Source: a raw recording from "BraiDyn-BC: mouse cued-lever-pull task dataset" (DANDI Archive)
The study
Water-restricted, head-fixed mice learned over 15 sessions to pull a lever with the right forelimb within 1 s of a tone and hold it for a water drop, while the dorsal cortex was imaged.

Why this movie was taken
One of many sessions collected to relate cortex-wide activity to movement and learning; not chosen for its content. Awake female VGluT1-Cre::Ai162 mouse, 127 days old, training day 13. GCaMP6s in excitatory neurons reports population calcium, not single cells. Wide-field view through intact skull: olfactory bulbs top, visual cortex bottom, left hemisphere left. Left panel: blue-excited fluorescence, fixed contrast. Right panel: blue minus violet-excited dF/F, brighter = more active, -5.6% (black) to +24.7% (white), relative to each pixel's 25th percentile in this clip; some blood-flow signal remains on vessels. 199 frames, 0-59.4 s, each averaging 9 raw frames (about 0.3 s), so fast events blur. Spatial scale not recorded. Tones (0.2 s): 3.9, 23.8, 31.1, 51.8, 59.0 s (successful pulls); 12.6 s (pull too short); 18.4 s (missed). Water: 4.3, 24.5, 31.7, 52.3 s. Pulls without a tone: 7.7, 36.9-38.3, 41.7-42.1, 46.7-47.0 s. Licks accompany most pulls.

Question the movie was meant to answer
Does cortical activity change around tones, pulls, licking and water, and if so where and when?

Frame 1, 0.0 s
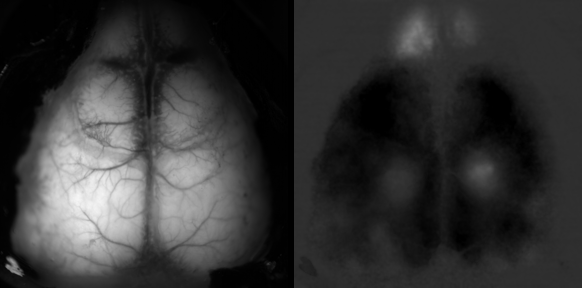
The dorsal cortex of an awake mouse is seen through intact skull as two hemispheres, with the olfactory bulbs in front and the superior sagittal sinus between them. VGluT1-positive excitatory neurons carry GCaMP6s. When they fire, calcium enters and the sensor brightens, so each patch reports the summed activity of many cell bodies and processes, mostly in the upper layers. Motor areas lie frontally, limb and whisker somatosensory areas further back and to the side, and visual areas at the rear. In rodents, forelimb control is largely crossed, so the left motor and forelimb sensory cortex should serve the right-paw pull, whereas licking usually engages both sides. The session probes how these areas respond to tone, pull, lick and water in a well-trained animal.

Now, almost four seconds before the first tone, most of the cortex is quiet: frontal and lateral areas on both sides sit below their own baseline. Activity is local instead. A focus in the right mid-dorsal cortex, probably limb or trunk somatosensory, has a weaker partner on the left. The load sensor reads only about a fifth of its session average, so a spontaneous event or a slight limb shift is likelier than a real change of posture. The olfactory bulbs are also active, the left more strongly, perhaps with sniffing. With no earlier frame, I cannot tell whether these signals are rising or fading.

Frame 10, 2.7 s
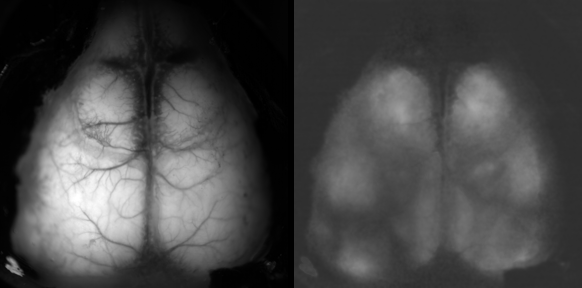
The excitatory network moves from quiet into a broad, two-sided active state more than a second before the first tone and without a recorded pull, so neither can be the trigger. Medial frontal cortex rises faintly by 0.6 s and wider frontal cortex by 0.9 s. Lateral patches, probably whisker somatosensory cortex, follow by 1.2-1.5 s, together with the caudal rim of left, presumably visual, cortex, which then dims; right visual cortex joins at 1.8 s and the left returns by 2.4 s. Between 2.4 and 2.7 s both frontal areas brighten sharply, and strips beside the posterior midline, probably retrosplenial cortex, join in. The load sensor stays near a fifth of its session average, so a gross body movement is unlikely. Rising arousal or whisking, carried by callosal and thalamic links and neuromodulators, would fit, though face movement is not recorded.

The olfactory bulb signal fades by 1.8 s. The right limb focus instead strengthens, from about 1% at 0.3 s to about 9% at 1.8 s, and is still visible at 2.7 s, while its left partner disappears by 0.6 s and that region recovers only diffusely, to about 4%. This argues against a paired limb movement; the narrow streak within the focus may include some vessel signal.

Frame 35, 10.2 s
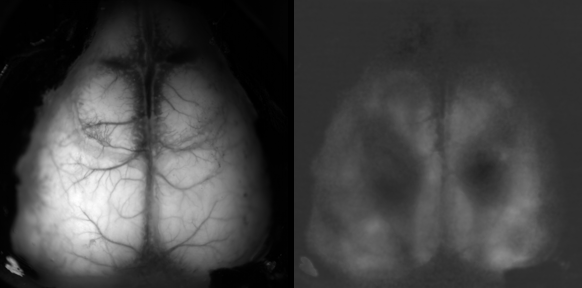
The excitatory network swings from a limb-centred state around the rewarded pull to nearly its inverse. The earlier frontal surge, renewed briefly with retrosplenial cortex at 3.3 s, has largely faded by the 3.9 s tone. Within about 0.3 s of pull onset both mid-dorsal patches, probably limb and trunk somatosensory cortex, rise together with lateral and weak frontolateral activity, and by 5.1 s they reach about 14% while medial frontal cortex is low. This two-sided response fits reafference from pulling, posture and licking better than a right-paw signal alone. The sinus and its branches also brighten during the pull and licks, probably from blood volume or brain movement. The olfactory bulbs are active from 4.2 s until about 7.8 s, perhaps with sniffing.

Limb activity outlasts the lever hold and licks, which both end at 5.8 s, by more than a second, while the load sensor still reads about average. It is already falling before the brief untoned pull at 7.7 s, as is frontal cortex, so the left limb area outlasting the right then looks more like slower decay than right-paw use. Frontal cortex recovers briefly at 8.4-8.7 s while posterior cortex is at its lowest. After a widespread low at 9.0 s, medial frontal, retrosplenial and posterior cortex recover while limb areas stay low, perhaps a quieter-body state.

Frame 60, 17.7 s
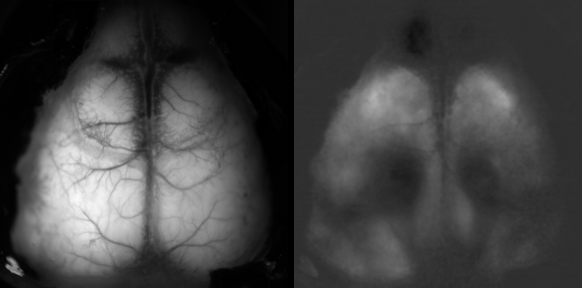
The excitatory network fires a strong visual burst while the animal is still, then repeats its movement-linked sequence without a reward, so water is not needed for that sequence. At 10.8 s both visual areas leap from about 3% to more than 20% in one 0.3 s step, with retrosplenial cortex near 10%, no tone or recorded pull, and the load sensor far below average. The burst is nearly gone by 11.4 s, leaving medial frontal and retrosplenial cortex active and limb areas low. That midline pattern has mostly faded by 12.3 s, so its decline precedes both the 12.6 s tone and the pull.

From 12.9 s, frontolateral motor, lateral and limb somatosensory cortex rise together on both sides, reaching 15-20% by 13.8 s during the too-short pull, while retrosplenial cortex is low. Movement commands, reafference and the recorded licking could combine here. The sinus brightens only once licking starts, again suggesting a blood or motion contribution. Frontal activity drops first: at 15.3 s, more than a second after lever and licks have stopped, limb areas remain high and the load sensor is still above average, so continuing body movement probably sustains them. The olfactory bulbs are also near their peak, the left more strongly.

After a low at 16.5 s that spares left visual cortex, frontal cortex rises bilaterally by 17.7 s with quiet limb areas. This precedes the 18.4 s tone, so it is spontaneous or perhaps anticipatory.

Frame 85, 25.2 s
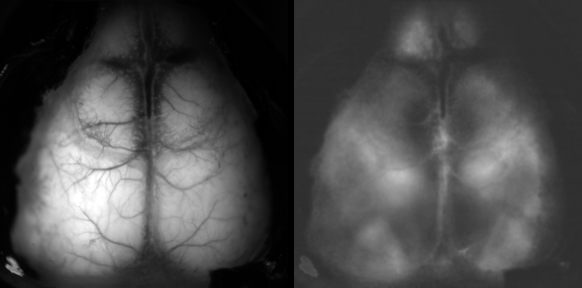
The cortex alternates between frontal surges and posterior bursts across the missed trial, before the rewarded movement begins. Frontolateral motor cortex peaks at 18.0, 19.8, 21.6 and 23.4 s, about every 1.8 s, although the lever does not move until 24.2 s and the load sensor is low. Such surges may be motor preparation or licking drive that stays below threshold, or spontaneous rhythm; they do not by themselves produce a pull.

Visual cortex starts to rise by 18.0 s, before the unanswered 18.4 s tone, and peaks near 20% on both sides at 18.9-19.2 s. It bursts again at 21.9 s with no tone, from below baseline to about 12% on the left and 18% on the right, with retrosplenial cortex, which peaks at 22.5 s and is already fading at 22.8 s. The tone is therefore a poor explanation for either burst; eye movement, whisking or an arousal shift remain possible. Visual cortex dips at 21.3-21.6 s as frontal cortex rises, perhaps through inhibition or residual blood signal.

The last frontal surge precedes the 23.8 s tone by about half a second, so it cannot be a response to it. From 24.0-24.6 s, around pull and water, limb areas climb on both sides to about 15% and are still there at 25.2 s, while frontal cortex fades and the olfactory bulbs and sinus brighten. This closely repeats 5.1 s, strengthening the reafference reading, with blood or motion contributing at the sinus.

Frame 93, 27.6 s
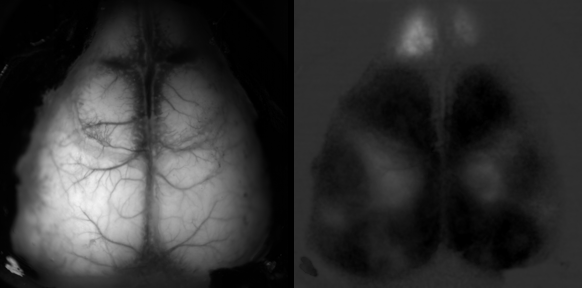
The cortex leaves its reward-related state in two steps, front before limb. After the 24.5 s water, frontal activity is nearly gone by 26.1 s, while limb and adjoining lateral somatosensory areas on both sides hold near their 15% plateau until 26.7 s. Lever and licks have both stopped by 26.0 s, yet the load sensor still reads near its average, so reafference from continuing body or postural movement explains the persistence better than licking; slow GCaMP6s decay may add to it. The sinus fades by 26.1 s, so its blood or motion signal cannot explain the persisting limb patches.

Between 26.7 and 27.3 s the whole cortex drops abruptly, and by 27.6 s frontal, retrosplenial and visual areas lie below baseline, with only dim limb patches left. This repeats the lows at 9.0 and 16.5 s. Neurons probably fall quiet together as movement ends, with GCaMP6s decay smoothing the fall and delayed, imperfectly subtracted blood inflow perhaps deepening it. The olfactory bulbs stay bright, the left more, so their drive, perhaps sniffing, is separate.

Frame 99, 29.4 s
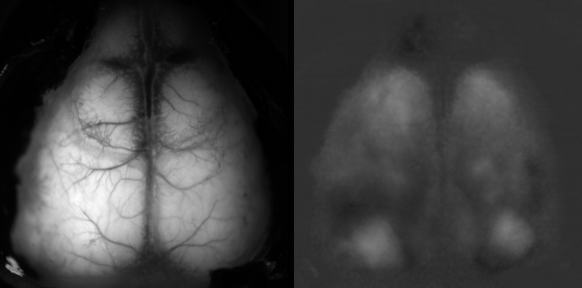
The excitatory network rebuilds from its post-reward low, front to back, with no tone, recorded pull or water, and is active well before the 31.1 s tone. The low is not uniform: retrosplenial and visual cortex sink further until 28.2 s, while paired medial frontal foci, probably secondary motor cortex, already emerge. By 28.5-28.8 s these foci strengthen and lateral, probably whisker or orofacial, patches appear; retrosplenial cortex then joins. Frontal activity is broad by 29.1 s, and both visual areas brighten and persist to 29.4 s as retrosplenial signal eases.

Visual cortex climbs from its deepest dip to well above baseline within about 0.9 s, fast enough to suggest renewed firing rather than blood clearance alone. Arousal, whisking or eye movement could drive this through frontal-to-posterior and thalamic pathways; anticipation remains possible. Left limb cortex fades early, while a right focus lingers and is weakly visible again at 29.4 s.

The olfactory bulbs fade as cortex recovers, the left dipping below baseline, which supports a separate drive.

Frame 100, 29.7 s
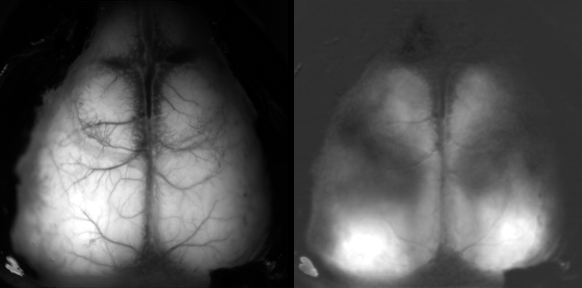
Visual cortex fires in a strong, synchronous burst on both sides within a single 0.3 s step, 1.4 s before the next tone and without a recorded pull. The foci present at 29.4 s reach the top of the display range and spread, probably into neighbouring higher visual areas, though scattered fluorescence widens them; even bright material outside the cortex lights up. Vessels stand out as darker lines across the active cortex, so neuronal calcium explains the surge better than blood flow.

Retrosplenial cortex rebounds with it and joins medial frontal cortex as a continuous midline band, while frontolateral cortex fades, most clearly on the left, and the right limb focus disappears. Medial frontal, retrosplenial and visual areas are known to be reciprocally connected, so this is probably one network switching on together. The load sensor is at a fifth of its average, so whole-body movement is an unlikely trigger; an eye movement, a change in light or an arousal shift could be one.

The visual bursts at 10.8 and 21.9 s also came without a tone, and the one at 18.9 s began rising before its tone, so a tone is evidently not required.

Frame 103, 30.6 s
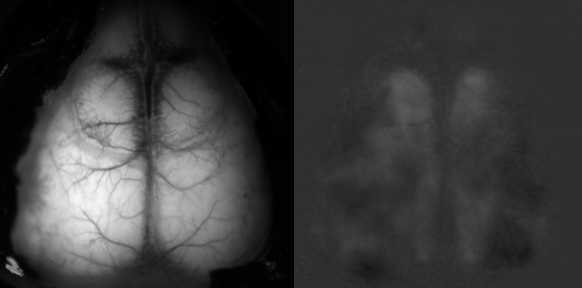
The synchronous burst ends almost as fast as it began, but first it spreads. By 30.0 s visual cortex is already dimming on both sides, the right more, while frontal cortex strengthens and frontolateral and lateral, probably whisker or orofacial, areas fill in. Activity now rings both limb areas, which remain near baseline, so a limb movement is an unlikely driver. The visual-then-frontal order fits spread through cortico-cortical or thalamic links, though a shared arousal or eye-movement signal arriving at different times would look similar.

By 30.3 s the whole ring fades, with retrosplenial cortex relatively preserved. At 30.6 s only weak medial frontal foci, probably secondary motor cortex, and faint retrosplenial strips remain, while parts of visual cortex dip below baseline. So steep a fall for slow GCaMP6s, from over 20% to about zero in 0.9 s, implies that firing stopped abruptly, perhaps through recurrent inhibition; delayed blood inflow may deepen the dip. The cortex is mostly quiet half a second before the 31.1 s tone, though the alternating surges of 18-23 s show that quiet at one moment does not rule out frontal activity just before a tone.

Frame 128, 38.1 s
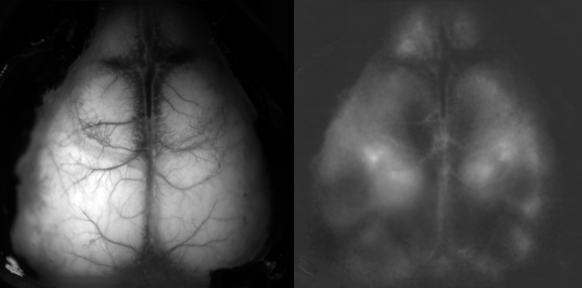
The cortex runs the reward sequence again, and after a still interval with two visual bursts it repeats the movement phase without tone or water. Frontolateral cortex rises from 30.9 s, around tone onset, and by 31.8 s, just after water, frontolateral motor and lateral somatosensory cortex are broadly active. By 33.0 s activity concentrates in both limb areas, as reafference would predict. The sinus flares from 31.5-31.8 s, as licking starts, and is dim by 33.0 s, as it ends; a movement-linked shift in venous blood or a small brain displacement explains that better than slower activity-driven inflow.

At 34.2-34.5 s, with lever and licks stopped, visual cortex bursts on both sides, the left more (17% against 9%), while medial frontal cortex is low and retrosplenial cortex joins only weakly and late. Visual areas can therefore activate largely without that network, which qualifies my 29.7 s reading. Frontal and limb cortex reach a deep low by 35.7 s; the olfactory bulbs fade more slowly.

From that low, visual cortex fires again at 36.0-36.3 s, above 20% on both sides, now with the midline band. It collapses as the untoned pull begins at 36.9 s, when medial frontal cortex, probably secondary motor, is strongest and limb areas are low. By 38.1 s limb areas dominate, with an extra anterolateral focus brighter on the left, probably forelimb cortex, fitting crossed right-paw control.

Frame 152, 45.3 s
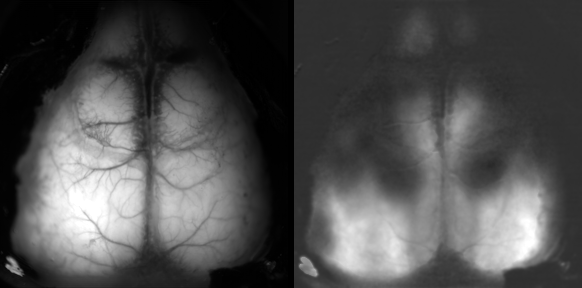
The excitatory network winds down after the long untoned pull, engages again for a short one, and falls twice into the posterior state without a tone or recorded pull. At 39.3 s, a second after the lever is released, medial frontal and retrosplenial cortex are deeply low while limb areas persist, slightly more on the right; the load sensor remains above average. Only small posterolateral foci, perhaps higher visual areas, stand out at 40.5 s.

As the short pull begins at 41.7 s, frontal motor cortex is strongly active on both sides, with retrosplenial cortex. By 42.3 s limb areas follow, at about 10%, with an anterolateral focus of about 14% on the left and 11% on the right, probably forelimb cortex and again in line with crossed right-paw control. They fade by 42.9 s, when frontal cortex is below baseline and the remnant is right-biased.

Visual cortex then bursts at 43.2-43.5 s, the right more, and frontolateral cortex surges at 43.8 s with no pull. After a low at 44.7 s, visual cortex fires intensely on both sides by 45.3 s with a medial frontal-retrosplenial band, while limb areas stay low. This repeats 29.7 s, supporting a recurring internal state, perhaps arousal or eye movement. The dark vessels and spared limb areas argue against a uniform light change or blood-flow explanation.

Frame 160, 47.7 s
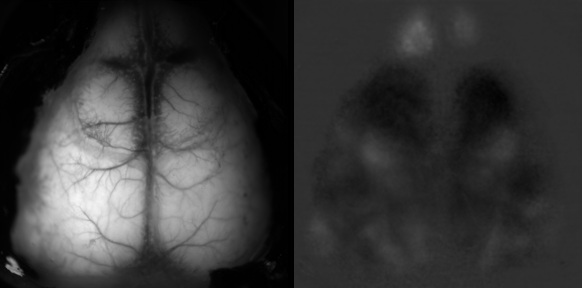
The cortex leaves its posterior state and runs a fast pull sequence without tone or water. Visual cortex loses much of its activity by 45.6 s, and by 46.2 s part of it on the left is below baseline. Medial frontal and retrosplenial cortex stay active, so this midline network can outlast the visual burst and is at least partly separable from it.

At 46.5 s, around the start of the pull, frontolateral motor cortex surges on both sides while limb areas are still low, and visual cortex reactivates mainly on the right. By 46.8 s limb areas have joined and nearly the whole cortex is active. That order fits motor drive followed by reafference, perhaps with arousal adding the global component; the sinus stays relatively dark, with only one lick contact recorded, which argues against blood volume alone.

By 47.4 s mainly limb areas remain, slightly stronger on the left, and by 47.7 s frontal cortex is deeply low. Limb activity ends within about 0.4 s of the lever's release, far sooner than after water, but this pull lasted only 0.3 s and the load sensor is low. Brief movement, rather than missing reward, can explain the difference: the unrewarded 1.4 s pull at 36.9 s kept limb areas active to 39.0 s. The olfactory bulbs brighten with the pull and stay up as the cortex falls.

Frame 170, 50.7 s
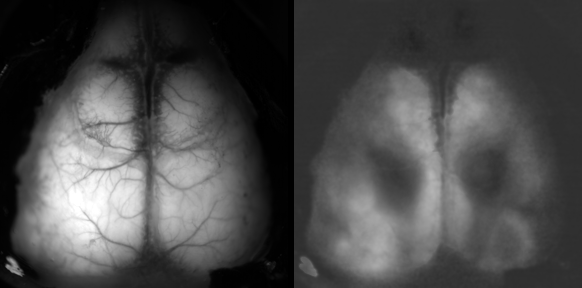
The excitatory network drops to one of its deepest lows at 48.0 s, then fires another posterior burst, about 1.5 s after the pull and this time lopsided, before rebuilding along the midline ahead of the 51.8 s tone. By 48.3 s right visual cortex is strongly active, with only a smaller posterolateral focus on the left; by 48.6 s it peaks as frontolateral cortex joins and limb areas stay low. Retrosplenial cortex is only weakly involved, further evidence that visual and midline networks are separable. The asymmetry suggests one-sided visual input or an eye movement more than arousal alone, though neither is recorded, and the load sensor shows an almost still body.

By 49.2 s nearly all but the anterior frontal rim is at or below baseline. Retrosplenial cortex then leads, left first, and medial frontal cortex strengthens by 50.7 s, so recovery need not run front to back as at 27.6-29.4 s. Left visual cortex is now the stronger side, while the right shows a dim centre with a brighter rim, perhaps primary visual cortex still suppressed amid active higher areas. The olfactory bulbs fade below baseline, again opposite to cortex.

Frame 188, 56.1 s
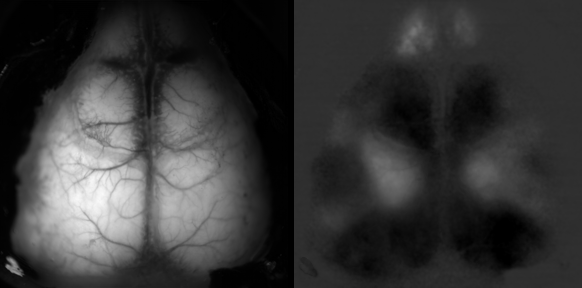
The excitatory network runs its last complete reward sequence, and the limb phase is prolonged. By 51.6 s, just before the tone, the retrosplenial and visual activity of 50.7 s has collapsed, leaving medial frontal foci, lateral, probably whisker or orofacial, patches and a faint right limb focus. By 52.5 s, just after pull and water, frontolateral motor and lateral somatosensory cortex are broadly active. The limb focus is clearer on the right, so it is not a simple crossed right-paw signal. The sinus flares with the licks, then is nearly gone by 54.3 s.

Frontal cortex fades from 53.1-53.4 s, but limb and lateral areas stay high on both sides until 55.2 s, far longer than after the unrewarded pull at 47 s. The lever was held for 2.2 s here against 0.3 s there, and limb activity outlasts both hold and licks, which end at 54.2 s, by about a second while the load sensor stays well above average. Sustained body-movement and posture reafference therefore fits better than reward or licking alone. Visual cortex stays moderately active while retrosplenial cortex is low, so the two again separate.

By 56.1 s frontal and visual areas are deeply below baseline and only dimmed limb patches remain. This is the usual abrupt stop, perhaps deepened by blood inflow. The olfactory bulbs, the left more, outlast most of the cortex.

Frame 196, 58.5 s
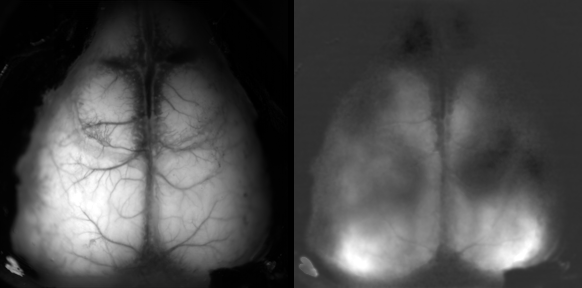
The excitatory network restarts from its post-reward low at the back this time, with two visual bursts before the 59.0 s tone and no recorded pull. Limb areas fade and visual cortex is at its darkest at 56.4 s, yet by 57.0 s paired visual foci appear while frontal and retrosplenial cortex stay near or below baseline. They surge by 57.3 s, the right more. The midline retrosplenial-medial frontal band becomes clear only at 57.6 s, as the visual signal dims.

Visual cortex therefore needs no visible frontal lead; recovery can start from several places, perhaps wherever thalamic input or rebound from inhibition acts first. By 58.2 s visual activity shrinks to lateral foci while medial frontal cortex strengthens, then both visual areas reignite at 58.5 s, brightest on the left.

Left limb and lateral areas rise modestly while the right stay low, so this is not one uniform arousal signal. Eye movement or visual input remains possible; bright material outside cortex also flickers, probably from scattered light. The olfactory bulbs again fall as cortex recovers.

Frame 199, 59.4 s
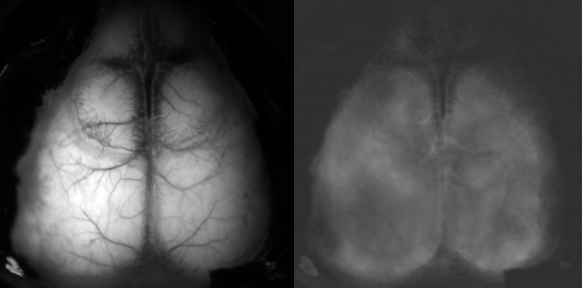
The excitatory network switches from its posterior state into the opening of a movement sequence. At 58.8 s the visual burst spreads on both sides, with a dimmer core inside a bright rim on the right, probably primary visual cortex ringed by higher areas, while medial frontal cortex stays active. By 59.1 s, around the tone, visual activity has dropped steeply; similar collapses occurred without a tone, so the tone need not be the cause.

By 59.4 s, just after the pull, lateral somatosensory cortex fills in and limb areas rise on both sides by similar amounts, to about 7-8%, while frontolateral cortex is only weakly active. Early reafference fits this better than a strong frontal lead, as at 4.2 s. Midline vessel edges brighten faintly, as in the other pulls, and the olfactory bulbs recover from their dip.

Across the clip, movement recurrently engages limb cortex, often after frontolateral cortex. Limb activity lasts as long as the lever is held and the body keeps moving, with or without water. Visual bursts, midline activity and frontolateral surges also arise without a tone or pull. The clip ends before this trial's reward phase.

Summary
VGluT1 excitatory neurons, reported as population calcium by GCaMP6s, move the dorsal cortex between a few recurring states. In the movement state, frontolateral motor cortex often rises first (36.9, 41.7, 46.5 s) or together with limb cortex (4.2, 12.9 s); limb and lateral somatosensory cortex then stay active as frontal cortex fades. This fits motor drive and reafference. It appears around rewarded pulls (4.2-7.2, 24.0-26.7, 31.5-33.6, 52.2-55.8 s), a too-short pull (12.9-15.6 s) and untoned pulls (37.2-39.0, 42.0-42.6, 46.8-47.4 s). Frontolateral cortex also surges without a pull (18.0, 19.8, 21.6, 43.8 s). Lows follow movement or a burst (9.0, 16.8, 28.2, 35.7, 39.6, 44.7, 48.0, 56.4 s), probably as firing stops, perhaps deepened by residual blood signal. In a posterior state, visual cortex fires in brief bursts (10.8, 19.2, 21.9, 29.7, 34.5, 36.3, 43.5, 45.3, 48.6, 57.3, 58.8 s), often with a retrosplenial-medial frontal band. The olfactory bulbs often outlast cortex. At 59.4 s another movement sequence is beginning.

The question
Partly answered. Limb somatosensory cortex on both sides rises within about 0.3 s of all sustained pulls and then tracks body movement: in 2 s bins it correlates with the load sensor at 0.90-0.94 (0.75-0.91 in three other sessions), against about 0.3 for visual cortex. Its duration follows lever hold (0.3-2.2 s) rather than reward: unrewarded pulls of 1.2 and 1.4 s kept it up for 2-3 s, and after water it outlasts the last lick by about a second (26.7, 55.2 s). Water and licking therefore show no separable effect here. Frontolateral cortex can rise before the tone (23.4 s). No tone response can be isolated: the burst peaking at 19.2 s began before the missed tone at 18.4 s, and similar bursts need no tone. Pull, lick and reward overlap, 0.3 s averaging blurs order, and trials are few.

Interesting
1. Visual cortex bursts eleven times in a minute without a tone needed, from near or below baseline to 12-25%, mostly while the body is still and halving within 0.3-0.6 s. They can be lopsided (48.6 s) or nearly free of the midline band (34.2 s). Similar bursts occur in this mouse a day earlier. Eye movement, visual input or an internal state shift could drive them. Aberrant events known in some GCaMP6 lines are usually shorter and more anterolateral, and often absent from visual cortex [PMC5604087], so they fit poorly but are not excluded. I am confident of the bursts, not of the cause. Test with pupil and eye tracking, darkness and local field potentials.

2. The limb focus shifts. In untoned pulls it peaks further forward and to the side, brighter on the left (38.4, 42.3, 47.1 s), probably in forelimb cortex serving the right paw. Late in long rewarded movements it peaks further back and nearer the midline on both sides (5.4, 26.1, 54.0 s), probably in hindlimb or trunk cortex. Longer holds may thus add whole-body posture to paw feedback; hold length and reward are confounded. Confidence is moderate. Test with touch-based somatotopic mapping and body video.

3. The olfactory bulbs are active in and after most pulls, rewarded (27.0, 55.2 s) or not (15.0, 39.0 s), peak after the last lick and dim as cortex recovers (29.4, 50.7 s), perhaps reflecting sniffing. The timing repeats, but the cause is a guess. Test with a nasal respiration sensor and odour-free air.

